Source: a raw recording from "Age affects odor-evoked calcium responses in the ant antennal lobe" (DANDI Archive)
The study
The authors image calcium in the antennal lobe of living clonal raider ants (Ooceraea biroi) and compare ants about two weeks old (nurse-like) with ants about two months old (forager-like). Stimuli are five general odorants and two alarm pheromones at 3% or 48% in paraffin oil, or the oil alone.

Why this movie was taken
It is one of many recordings made across odours, concentrations and ages, not chosen for what it shows. A 20-day-old worker receives 48% 4-methyl-3-heptanone, an alarm pheromone, triggered from 2.4 to 7.4 s. GCaMP6s in Orco-positive olfactory sensory neurons reports calcium in their axons in the glomeruli. Right antennal lobe; up is lateral, right is anterior, though the picture may be rotated or mirrored. Top row: mean of 4 planes 25-70 µm deep; bottom row: 85-130 µm. Left: fluorescence; right: change from the mean of the first 3 volumes (dark grey none, brighter a rise, black a fall). 40 volumes, 1.21 s apart, 0 to 47.18 s; pixels 0.385 µm. Only 8 of 33 planes are used, so some glomeruli are missed. Planes were aligned in x and y, but depth motion (flicker, lobe-wide mottling) and bleaching (slow dimming) are not corrected.

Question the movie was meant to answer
Does calcium in the glomeruli change around the time of this odour, and if so where, when and in which direction?

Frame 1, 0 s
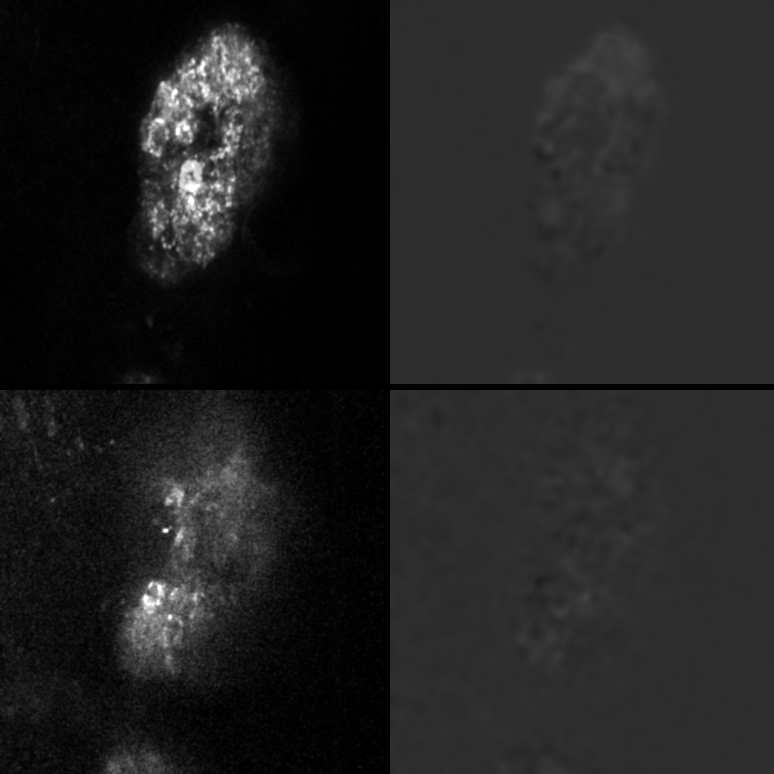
The antennal lobe is the ant's first olfactory relay. Sensory neurons in the antenna send their axons here and, as known from insects generally, those expressing the same odorant receptor converge on one glomerulus, where they drive projection neurons and local interneurons. Female ants have 270 to 500 glomeruli, depending on species, reflecting their expanded receptor family (PMC11160473). Each receptor works with the co-receptor Orco as a cation channel, so an odour that opens it should raise firing and let calcium into the axon terminals, where GCaMP6s reports it. Other glomeruli could dim if their neurons' spontaneous firing is suppressed. The experiment asks which glomeruli the alarm pheromone 4-methyl-3-heptanone engages; earlier work in this species describes alarm encoding as sparse (Hart et al. 2023, cited in PMC13692247).

The axons are now at rest, 2.4 s before the odour. Resting GCaMP6s outlines a densely innervated superficial lobe, with terminals as bright grains and several glomeruli as rings, probably because sensory axons end mainly in the glomerular rim. Brightness differences here may reflect axon density or expression as much as resting calcium. Deeper glomeruli are blurred by scattering, though a few rings stand out. The change maps show only faint mottling and no discrete glomerular signal, as expected for a volume that itself belongs to the baseline.

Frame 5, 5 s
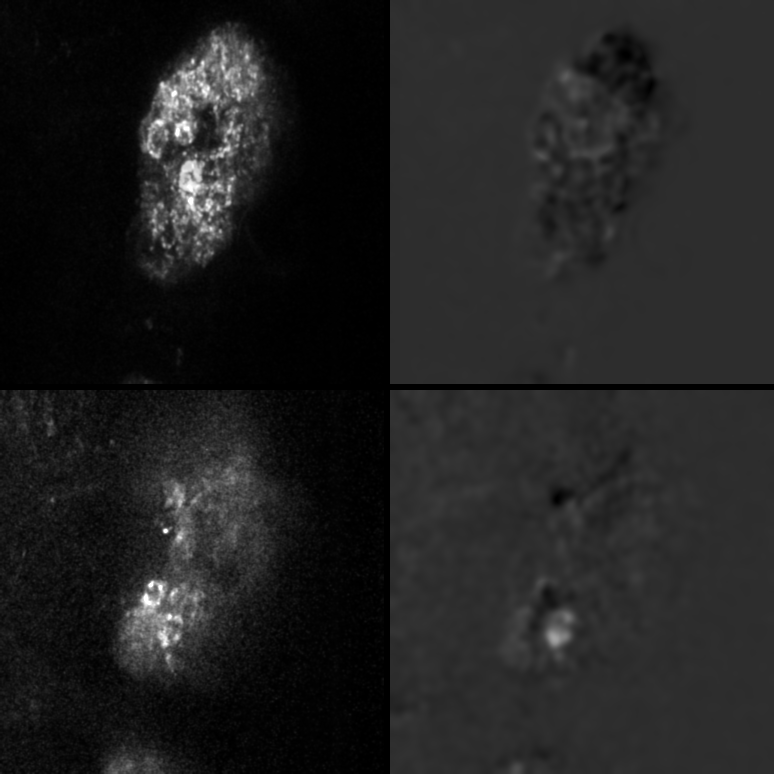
One glomerulus in the deeper, medial part of the lobe has probably begun to respond to the alarm pheromone. Calcium rises in its sensory axon terminals between the volumes at 3.6 and 4.8 s, 1.2 to 2.4 s after the trigger, taking their fluorescence from rest to nearly 40% above it. Its previously faint ring is now bright in the raw fluorescence, while the brighter ring beside it barely changes, so a general shift of the tissue is an unlikely explanation. The delay probably includes the odour's travel to the antenna. Odour-driven spikes opening presynaptic calcium channels would explain so compact a signal, since axons sharing a receptor converge here. Dimmer axons just posterior to it gain a similar fraction in the same volume, though with so little resting light that one volume is not convincing.

The superficial lobe shows no comparably discrete rise. Its lateral-anterior end darkens steadily from the first volume, before the odour is triggered, so this is not pheromone-driven suppression of firing. Bleaching and slow drift are likelier, and a similar loss develops there when this ant receives a general odorant. Mottling across the lobe, and a deep dark spot trailing a paired dark and light line, also point to movement. Whether the glomerular rise persists will test this reading.

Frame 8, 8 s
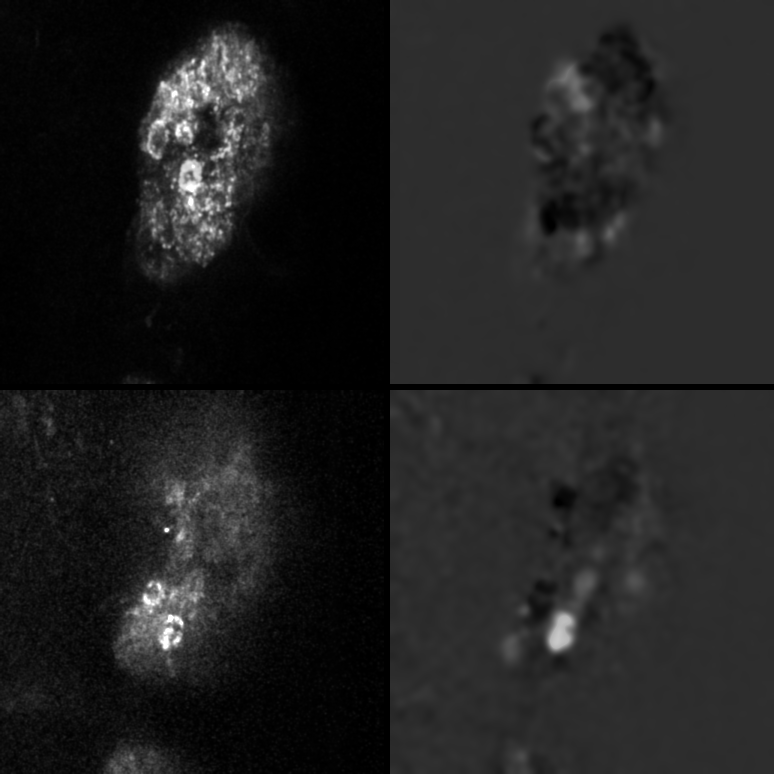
The sensory axons of the deep medial glomerulus keep gaining calcium, supporting an alarm-pheromone response. The rise is steepest up to about 6 s, then slows, reaching about 77% above rest at 7.3 and 8.5 s, and the glomerulus now stands out as a bright ring in raw fluorescence. Slowing would fit sustained firing while odour remains, with calcium entry approaching clearance, perhaps with some receptor adaptation. Calcium is still high at 8.5 s, about a second after the trigger ends, which is unsurprising given the delivery delay and GCaMP6s's slow decay.

The neighbouring ring now dims by about a tenth. Presynaptic inhibition from local interneurons could do this, but so could a focal shift, since the superficial lobe shows growing light and dark patches too. Three smaller deep rises, one posterior to the responding glomerulus and two anterior-lateral, build over these volumes. They look faint because their axons are dim at rest; in proportion the posterior one and the farther anterior-lateral one match the main glomerulus, and the nearer one reaches about 40%. They may be further responding glomeruli, though out-of-focus light or movement remain possible. A superficial patch at the lateral-posterior edge also gains almost 50%, but at the lobe's edge, beside patches that darken, a small depth shift could do this.

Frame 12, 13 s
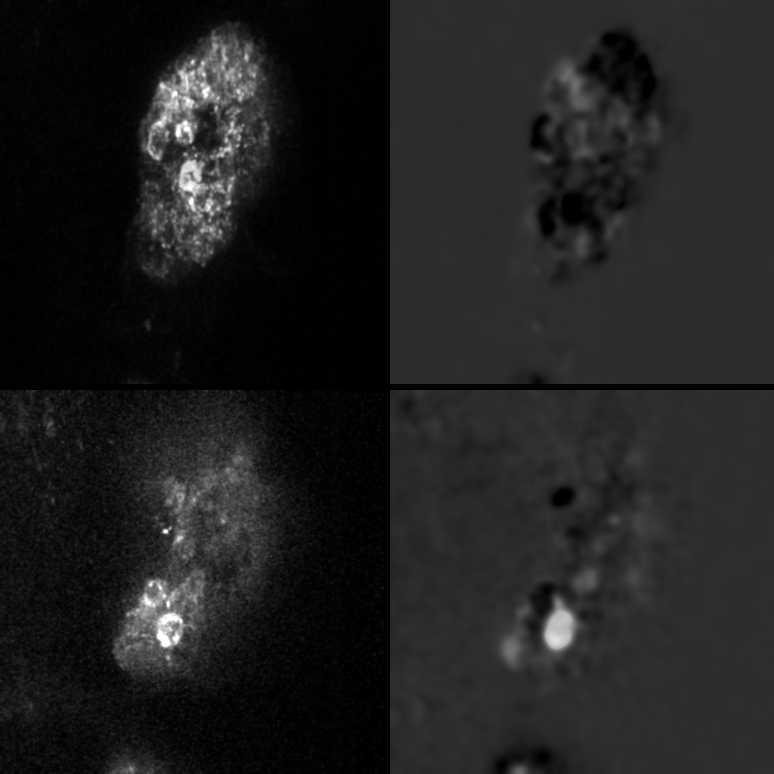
The sensory axons of the deep medial glomerulus go on gaining calcium after the odour trigger has ended. Their signal climbs from about 77% above rest at 8.5 s to roughly 100% between 10.9 and 13.3 s, almost 6 s after the trigger, so a return to baseline has not begun. Delivery delay and GCaMP6s's slow decay now seem too little on their own. At 48%, pheromone probably lingers in the airstream or on the antenna and keeps the receptors open. Prolonged firing could add to this, as strong odour pulses make fly sensory neurons keep firing after the pulse (PMC4994068), and so could slow calcium clearance.

The posterior rise grows most in proportion, nearly doubling to about 150% above its dim resting level, while the two anterior-lateral rises peak near 10 to 11 s and then weaken. Because they follow different courses from the main glomerulus, they are unlikely to be only its scattered light, so other receptor channels are probably responding too. Movement may still alter these signals: by 13.3 s the main ring looks fuller while its neighbour loses part of its outline, and superficial rings change shape as dark patches deepen, all suggesting a shift in depth. That weakens the case for inhibition of the neighbour. The onset soon after the trigger still favours an odour response in the main glomerulus.

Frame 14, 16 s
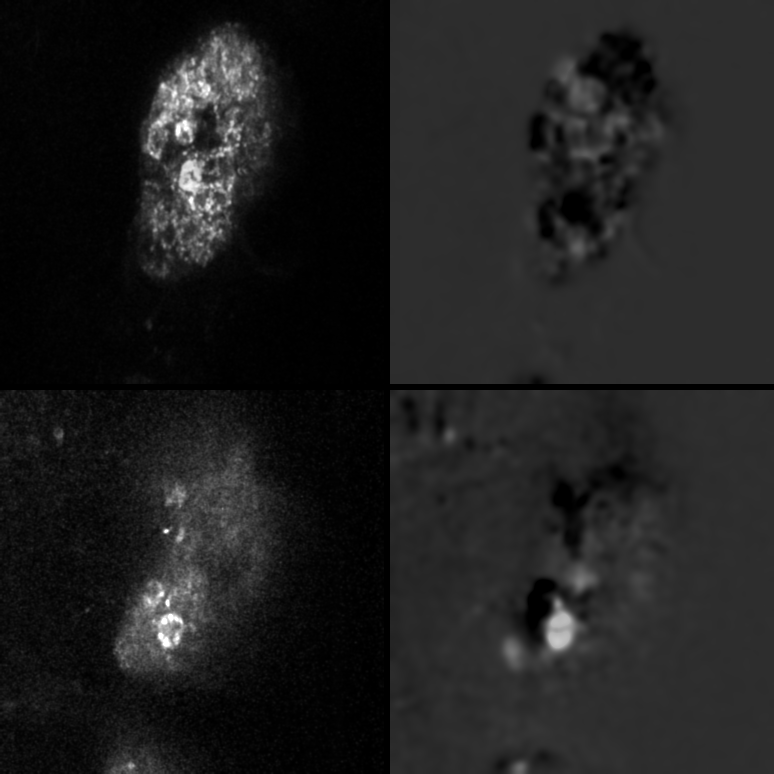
The sensory axons of the deep medial glomerulus still hold calcium well above rest about 8 s after the trigger ended, though the signal has eased from roughly 100% to just under 90%. This could be the start of recovery, as receptors lose odour or adapt and terminals clear calcium. The easing is complete by 14.5 s, before the clearest shift of the tissue, but it is little larger than the scatter between volumes. The thin darker line across the response and the change in the ring's shape at 15.7 s probably reflect a new focal section through the glomerulus.

The deep brain probably shifts in depth between 14.5 and 15.7 s. Deep lateral glomeruli blur and darken together, the neighbouring ring breaks into fragments, and streaks outside the lobe change too; inhibition confined to olfactory axons would not explain all this. The superficial rings keep their places, so the movement may have begun only while the deeper planes of this volume were being scanned. The main response outlasts the jolt, which favours real calcium over movement. The posterior rise and the nearer anterior-lateral one also remain, making them more plausible as responses. A rounded superficial patch brightens during the shift, too late and too coincident to call odour-driven.

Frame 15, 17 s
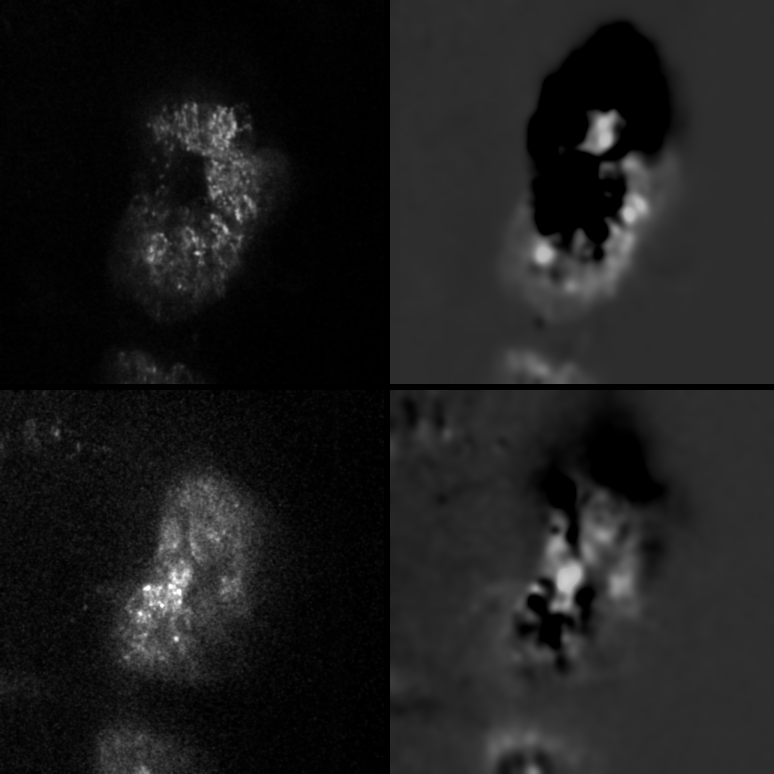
The brain lurches between 15.7 and 16.9 s, far more than in the earlier jolt, so this interval says little about odour-driven calcium. The superficial planes lose their familiar rings and show a dark core flanked by dense axon terminals, with a broader medial lobe. Tissue medial to the lobe, seen before only in the deeper planes, now appears in the superficial ones. The brain has therefore probably risen toward the objective, possibly with some tilt. Head muscles or gut movements could push it; alarm-induced struggling is possible, but one event cannot show that.

The main glomerulus vanishes from its place within one volume, too abruptly for GCaMP6s decay and alongside wholesale loss of its surroundings. It has left the planes, which is neither recovery nor inhibition. A ring now in the medial superficial lobe might be this glomerulus, but its identity is uncertain. The new bright patches are likewise newly sampled axons rather than responses. Recovery can be judged only if the brain settles back.

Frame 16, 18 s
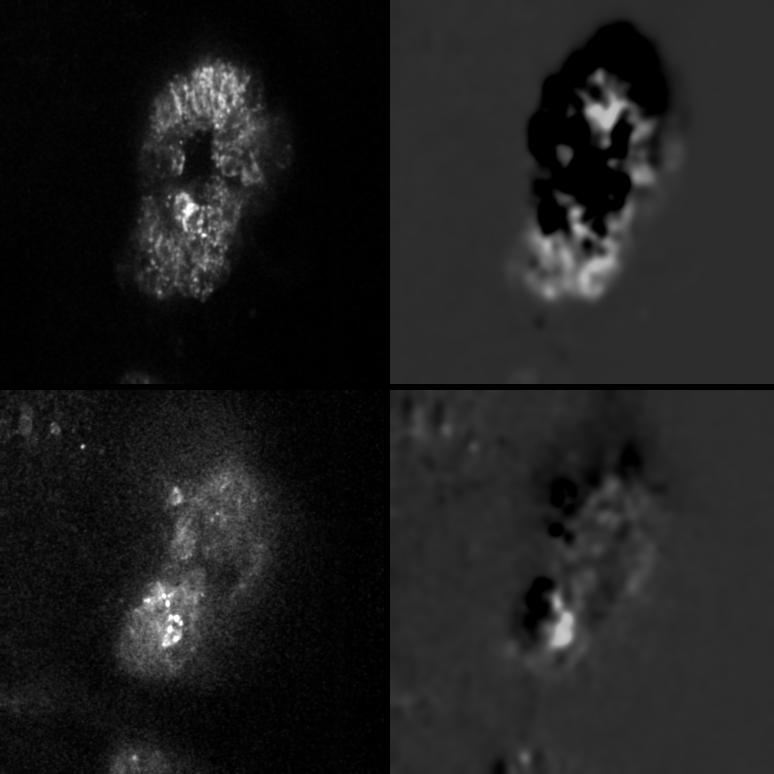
The brain is sinking back toward its earlier depth between 16.9 and 18.1 s, and the deep planes have largely recovered their earlier pattern. The superficial planes have not: the tissue medial to the lobe fades from them, and axon terminals close in around the dark core as the lateral cap fills out, but the familiar rings are still missing and most of the lateral lobe remains far below baseline. If each volume is scanned from the surface downward, the brain may have settled partway through this one, after the superficial planes were taken.

A compact cluster of bright, ring-like terminals stands out again in the deep medial lobe, close to where the responding glomerulus lay, at about 70% above that site's resting level. This is very probably the responding glomerulus with its calcium still raised, although a dark patch beside it, where baseline axons are missing, shows that the section is not quite the same and its level cannot be compared closely. The bright superficial glomerulus just medial to the core lies about 5 µm from a bright ring that was there before the lurch, so it is probably that same glomerulus, displaced. Neither is evidence of a new response.

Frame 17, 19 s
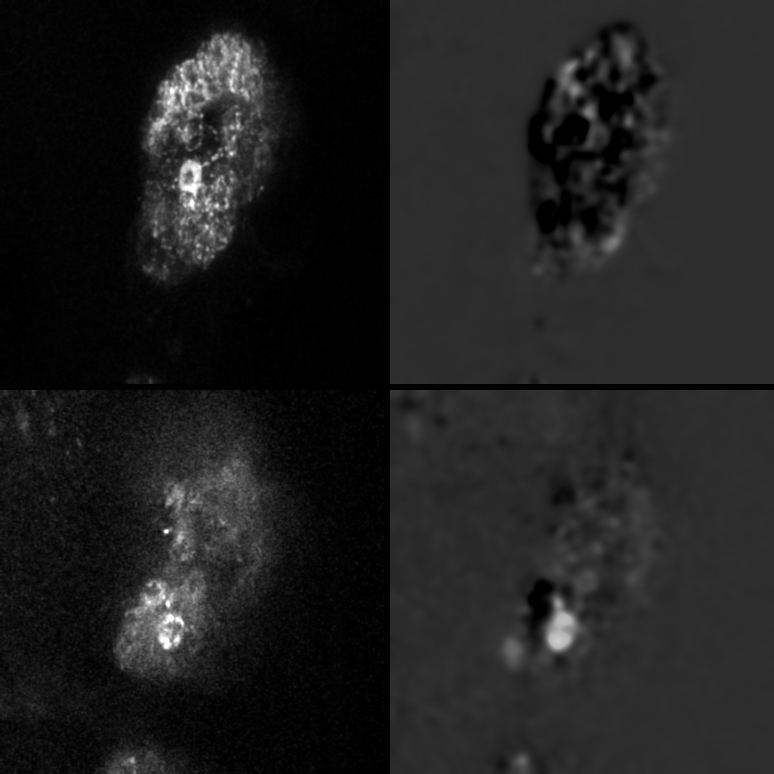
The brain settles much closer to its earlier depth between 18.1 and 19.4 s, and the sensory axons of the deep medial glomerulus are back in view with calcium about 80% above rest, about 12 s after the trigger ended. Their terminals again form a complete bright ring, with the dimmer neighbouring ring now separate beside it. This confirms the responding glomerulus as the source of last volume's bright cluster, and makes a displaced neighbour unlikely. The level is only slightly below that just before the lurch. Lingering pheromone or slow calcium clearance could still explain the persistence, but residual depth error prevents an exact comparison.

The posterior rise also reappears in its old place at more than double its dim resting level, which strengthens the case for a second response. Superficial axons regain much of their lateral cover, but patchy losses show that realignment is incomplete. The striking superficial ring medial to the core shows no matching rise, so its brightness is not evidence of an odour response. The neighbour's persistent dimming remains ambiguous between inhibition and displacement.

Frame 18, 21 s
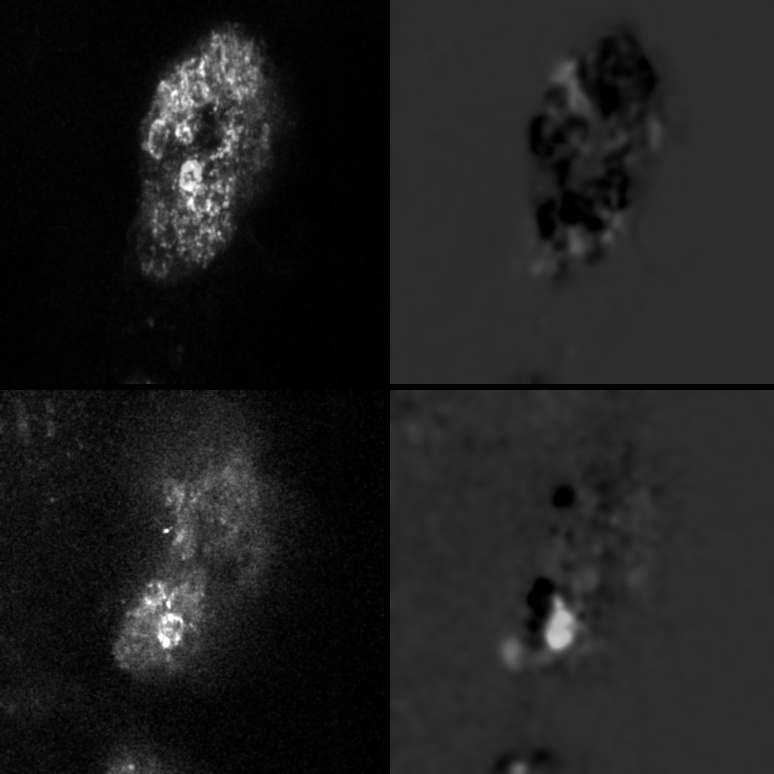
The brain keeps settling between 19.4 and 20.6 s, and the sensory axons of the deep medial glomerulus still hold raised calcium, about 13 s after the trigger ended. Their terminals keep the same bright ring, and the rise is about as strong as in the last volume, only more elongated. With the tissue now moving less, this is better evidence for persistence than the last volume, and it still shows no clear recovery. Lingering pheromone remains a likely cause. The posterior rise also holds its place and its size, still more than twice its dim resting level, consistent with a second responding glomerulus but not proof of one.

Superficial glomeruli posterior to the dark core regain their ring outlines, yet parts of them remain below baseline, so they are back in view without being fully realigned. The lateral-anterior end darkens again while other patches lighten; such uneven change fits residual depth error better than odour-driven inhibition. A compact loss in the deep lateral lobe sharpens too, probably because a bright structure has moved out of its baseline position.

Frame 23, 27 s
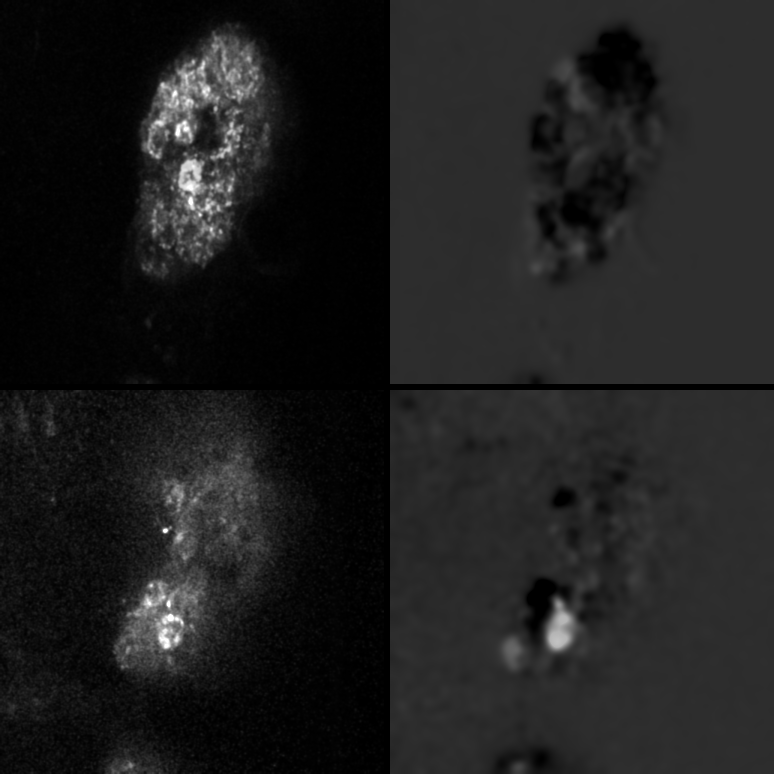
The sensory axons of the deep medial glomerulus still hold raised calcium about 19 s after the trigger ended, but the rise is slowly easing, from nearly 90% above rest at 20.6 s to about 75%. Its ring keeps its shape and place while the rise narrows and its lateral edge fades. With the brain much steadier, this may be the start of recovery, more credible than the earlier small dip, though bleaching or a small drift in depth could also contribute. GCaMP6s decay alone is too fast for so long a tail, and positive responses in most fly sensory glomeruli reach baseline within a 20 s recording (PMC5960692), so lingering pheromone, continued firing or slow calcium clearance remain likely.

The posterior rise stays in place at about 120% above its resting level and looks rounder, about the size of a glomerulus, which favours a second response. The anterior-lateral rises have sunk to less than half their peak. Superficial ring outlines hold steady while the lateral-anterior end darkens further, so the brain has probably settled at a slightly different depth. That offset could explain the neighbouring ring's lasting loss without inhibition, and may also inflate or mask part of the main rise.

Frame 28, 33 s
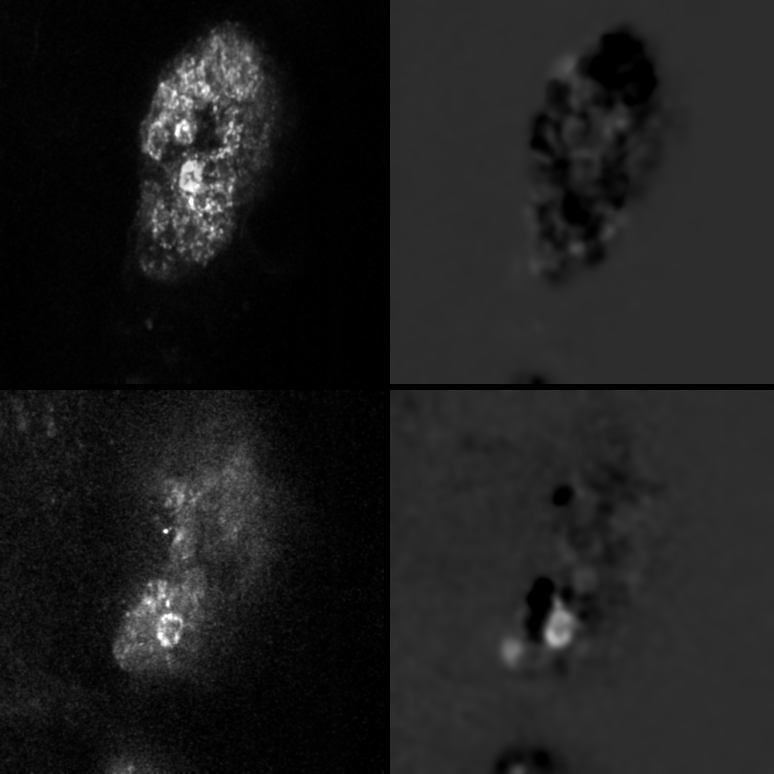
The sensory axons of the deep medial glomerulus continue to lose signal slowly, yet their calcium probably remains above rest about 25 s after the trigger ended, at a little over half the peak rise. The rise eases over several volumes and most clearly in the glomerular core, so by 32.7 s it has become a ring matching the bright rim in raw fluorescence. Sensory terminals concentrated in the rim would keep the strongest signal there as calcium clears and the core falls. A slightly different section through the glomerulus could also hollow it out, and the neighbouring ring blurs over the same volumes, so slow recovery and depth drift are probably mixed.

The posterior rise does not fade alongside it and even looks slightly brighter and more compact, back near 150% above its resting level. Bleaching alone would not produce that difference, but a slower response or a displaced glomerulus could. The nearer anterior-lateral patch, lateral to the main glomerulus, is almost back at its resting level, so its flicker over these volumes means little. Superficial losses stay largely in place, as expected from a lasting depth offset.

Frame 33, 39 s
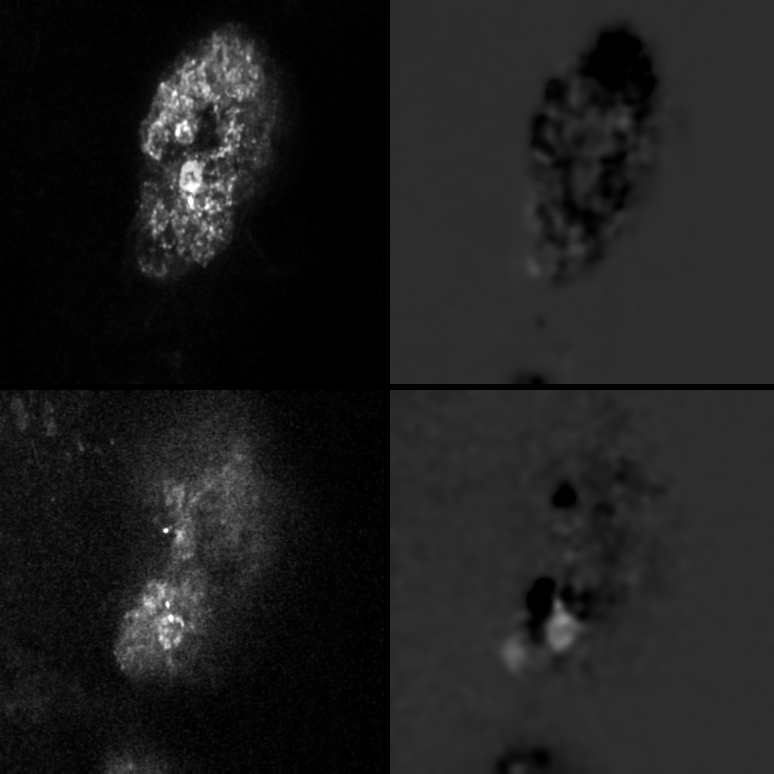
The sensory axons of the deep medial glomerulus keep losing signal, but they still sit above baseline about 31 s after the trigger ended. The decline is gradual across the volumes, and the once-solid ring of terminals is dimmer and broken into grains by 38.7 s. This fits slow recovery, with calcium entry dwindling as residual pheromone clears or receptors adapt. The rim now fades towards the level of the core, so the hollow ring seen at 32.7 s probably owed more to the depth of section than to calcium lasting longer in the rim.

The posterior rise, which I said was not fading, now weakens and spreads too. A shared decline could mean both glomeruli are recovering, but bleaching or defocus would also dim both. Small losses beside the main glomerulus darken over the same period, while the superficial pattern changes little, so some drift probably contributes and the true recovery rate remains uncertain.

